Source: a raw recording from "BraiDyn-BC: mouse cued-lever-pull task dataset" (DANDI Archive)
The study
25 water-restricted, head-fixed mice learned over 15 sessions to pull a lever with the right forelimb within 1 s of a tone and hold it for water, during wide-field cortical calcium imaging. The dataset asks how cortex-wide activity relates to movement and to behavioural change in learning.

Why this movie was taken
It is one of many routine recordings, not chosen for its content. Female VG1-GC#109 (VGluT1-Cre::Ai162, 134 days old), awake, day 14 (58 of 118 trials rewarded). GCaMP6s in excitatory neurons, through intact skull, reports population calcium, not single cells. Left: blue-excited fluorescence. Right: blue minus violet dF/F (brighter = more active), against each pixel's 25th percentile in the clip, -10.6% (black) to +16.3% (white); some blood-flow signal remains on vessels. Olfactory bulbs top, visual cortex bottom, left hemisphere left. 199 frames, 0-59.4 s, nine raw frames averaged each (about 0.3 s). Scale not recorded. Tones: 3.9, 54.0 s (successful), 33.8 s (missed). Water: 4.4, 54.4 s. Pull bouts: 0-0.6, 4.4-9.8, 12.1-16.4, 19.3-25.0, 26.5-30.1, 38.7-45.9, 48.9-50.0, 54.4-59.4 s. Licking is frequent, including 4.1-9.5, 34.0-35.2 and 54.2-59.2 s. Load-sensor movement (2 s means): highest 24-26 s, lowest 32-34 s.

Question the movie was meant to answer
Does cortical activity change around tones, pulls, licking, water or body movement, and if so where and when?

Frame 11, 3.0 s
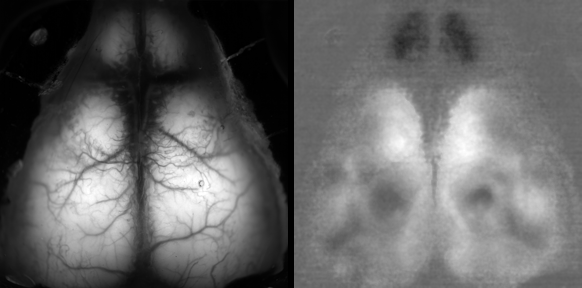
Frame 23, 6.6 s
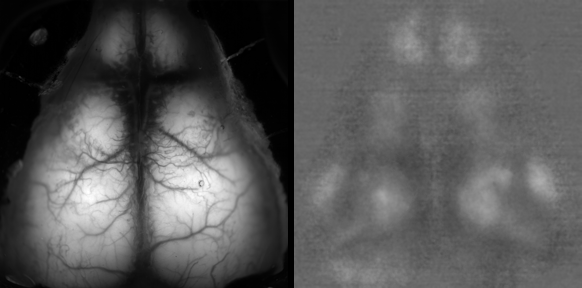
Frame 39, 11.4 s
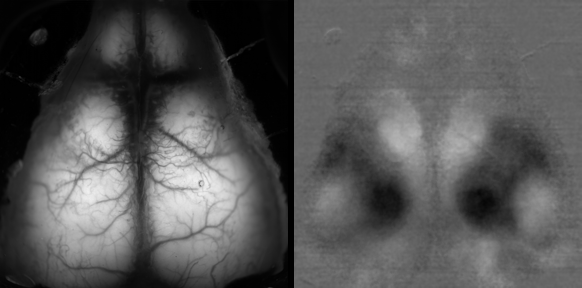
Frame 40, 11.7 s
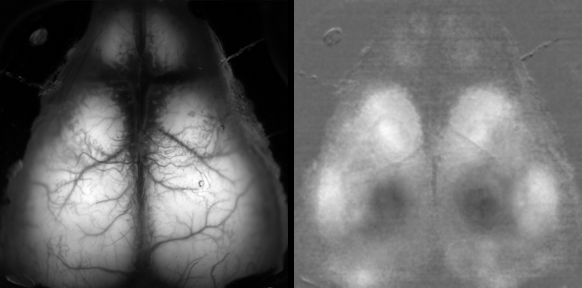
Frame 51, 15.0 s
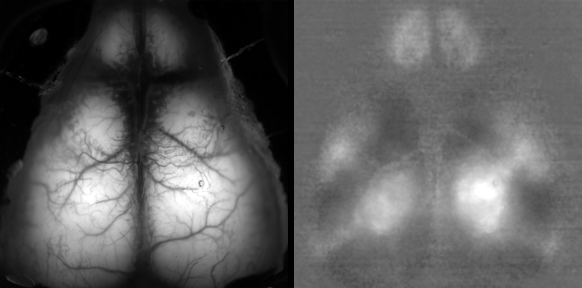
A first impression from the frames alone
Olfactory bulbs swing opposite to the medial waiting pattern and trail limb activity. Seen: the bulbs are deeply low while medial frontal cortex is high (3.0-4.8, 33.9, 47.4-48.0 s). They are strongly raised while cortex is active or already falling (9.9, 17.1, 21.9, 36.6, 50.7-51.0 s). The sign often differs from cortex in the same frame, so uniform illumination or correction error cannot explain it. The earlier comparison gave a lag of about 0.6 s behind limb cortex. Established: bulb activity depends on nasal airflow and also receives centrifugal and neuromodulatory input. Inference: respiration may be tied to the wait/move cycle, with slow or held breathing during waiting and renewed sniffing after movement. Top-down gain change is an alternative. Exception: the bulbs are still raised at 32.1 s as waiting begins, so the link is loose.

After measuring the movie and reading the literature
Mouse smell centre trails movement-related cortex
In six of six one-minute recordings from four mice, the smell centres' calcium signal matched movement-linked cortex best when read about 0.6 seconds later, although slower calcium dynamics could explain part or all of that delay, and an opposite swing against frontal cortex appeared in only one mouse.

First, what is missing: I had no breathing or pupil signal, no separate violet channel and no 30 Hz data. The proposed cause, held breath while waiting and sniffing afterwards, is therefore untested.

What is seen is clear. The olfactory bulbs swing by about 14% in the main movie, although no odour is part of the task. They are low when medial frontal cortex is high before pulls, and raised during or after limb-cortex activity; 4.8 and 32.1 s are exceptions. The bulbs move together (r 0.96), and neither background nor inferred violet change accounts for it here. Contamination is more of a concern in rec_16130899.

The timing repeats. In 6 of 6 movies from four mice the bulb follows limb-trunk cortex by 0.57-0.74 s. Against whole-cortex average it is 0.62-0.98 s, and all 12 half-clips agree in sign. The main clip alone is weak: r 0.42, a bootstrap range touching zero, and a failed cross-validated prediction. Among well-correlated cortical pixels none shares the delay in five movies and two do in the sixth. In the main movie a fifth of cortex is too weakly correlated to judge.

The opposition to frontal cortex is not general. It holds in 3 of 3 clips of mouse #109 and in 0 of 3 other mice, where the relation is positive. In #109 frontal cortex peaks before the pull; the difference probably lies in her frontal pattern (inference).

Why late? The bulb was higher after 42 of 46 pull onsets, tracks body movement, and relates to licking beyond limb-cortex history in 4 of 5 movies; the fifth shows nothing. This suits a slow readout of the active state by airflow or arousal. But bulb signals are slower than nearly all cortex in 5 of 6 movies, and smoothing limb activity fits as well as delaying it. Equally slow cortical pixels, available in two movies, do not lag, which only weakly argues against kinetics. Averaging limits timing to 0.3 s but cannot delay the bulb alone.

The nearest paper is the dataset's own (PMC12307678): bulb traces match pupil dilation, which follows pull onset, in one session. Odour-free sniff changes alter bulb output (PMC6306510). Yet sniffing preceded locomotion in stimulated rats (PMC9298976), so breathing does not automatically predict a late bulb. What is left as new is the measured lag and its repetition.

Verdict: the observation is real, the lag robust across six clips, its cause open, and the antiphase one animal's. Next, regress bulb signal on pupil and nose motion at 30 Hz in all 25 mice, then record nasal pressure.

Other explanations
Slower calcium handling in the bulb or imaging of bulb dendrites, no neural delay (about 25% as the whole cause of the lag; a likely contributor otherwise). For: low-pass fits, and OB autocorrelation is broader than nearly all cortex in 5/6. Against, weakly: in the two movies with cortical pixels at least as slow as OB, those pixels do not trail LT (median -0.32 s, n 44; +0.06 s, n 283). Not decisive, since slow input is not the same as slow kinetics.
Odour or retronasal input from licking water (about 10%). For: lick relation in 4/5. Against: none in rec_16130752, and OB follows pulls (r 0.77) in rec_16130688, where no licks were detected.
Medial frontal inhibition of the bulb (about 3%): antiphase in 1 of 4 mice.
Blood flow, motion, light (about 7%). Against: inferred violet OB SD 0.65-0.76% against 4.0-6.9% in 5/6. For: in rec_16130899 it is 1.63 against 2.41%, correlating 0.96 with corrected OB, and background correlates with OB in the three other mice (r 0.36-0.58; SD 0.9-2.5 grey against 26-41), so small contamination exists there.

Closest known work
Nearest: PMC12307678 (opened, passages), same dataset: OB resembles pupil, which follows pull onset, in one session. Left as new: a measured OB lag behind cortex in 6/6 movies of 4 mice, and the fact that the frontal antiphase is confined to one mouse.
PMC6306510 (opened, passages): without odour, inhalation duration alters baseline mitral/tufted activity; whole-cell, no cortex.
PMC3610170 (opened, passages): awake bulb GCaMP fluctuations predicted by sniffing; odour-evoked, no cortex.
PMC7378796 (opened, passages): airflow pattern and bulb sniff-locking vary with brain state; no cortex.
PMC9298976 (opened, passages): rats, OB ECoG sniffing band rises BEFORE locomotion under medial forebrain bundle stimulation; speaks against a simple 'sniffing comes late'.
PMC9671502 (opened; single hit for 'olfactory'): lever-pull wide-field, bulb used as landmark there.
PMC13738511 (opened, abstract only): rotational dynamics and cue-evoked pulls; OB not mentioned.
PMC8007577 (not opened, abstract seen): respiratory regime is state-specific.

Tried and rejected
MF antiphase as a rule: rejected. Negative over 80-93% of frontal-medial blocks in #109's three movies, 0-1% in the three other mice.
'No cortical pixel shares the lag' (my first wording): narrowed. With r>0.35 it is 0 pixels in 5 movies and 2 in rec_16130899. In the main movie 19% of active cortical pixels fall below that threshold, and 286 of 3057 pixels of any correlation peak at or beyond the OB lag.
'Limb cortex fell back during long licking' in rec_16130672: corrected. Over 22-44 s LT averaged 14.1% and OB 13.0%; only within 28-33 s (9.3 against 12.4) and 37-42 s (4.5 against 11.1) was LT lower.
Clean delay: not favoured over smoothing.
OB drop at pull end: inconsistent (OB up at 2/6, 2/8, 3/7 in #109; 8/10 in rec_16130752).
Cross-validated prediction of OB from LT in the main movie failed (R2 -0.08; a check, which then stopped with an error; not run for the others).
A check stopped part-way; remaining movies were done in a check.
Cannot be run here: nasal pressure, pupil or nose video, true violet channel, 30 Hz lags, nostril block, other mice.
Projection, averaging and excerpting: nine-frame averaging limits timing to 0.3 s, so the lag is about two frames and its decimals are interpolation, but averaging treats bulb and cortex alike and cannot itself delay one. The 25th-percentile baseline sets the zero and scale, not the timing. Wide-field light sums depth and cell parts, so different bulb compartments could make the slow signal. Clips are one minute per session; slow drift could matter, but all 12 half-clips agree in sign.

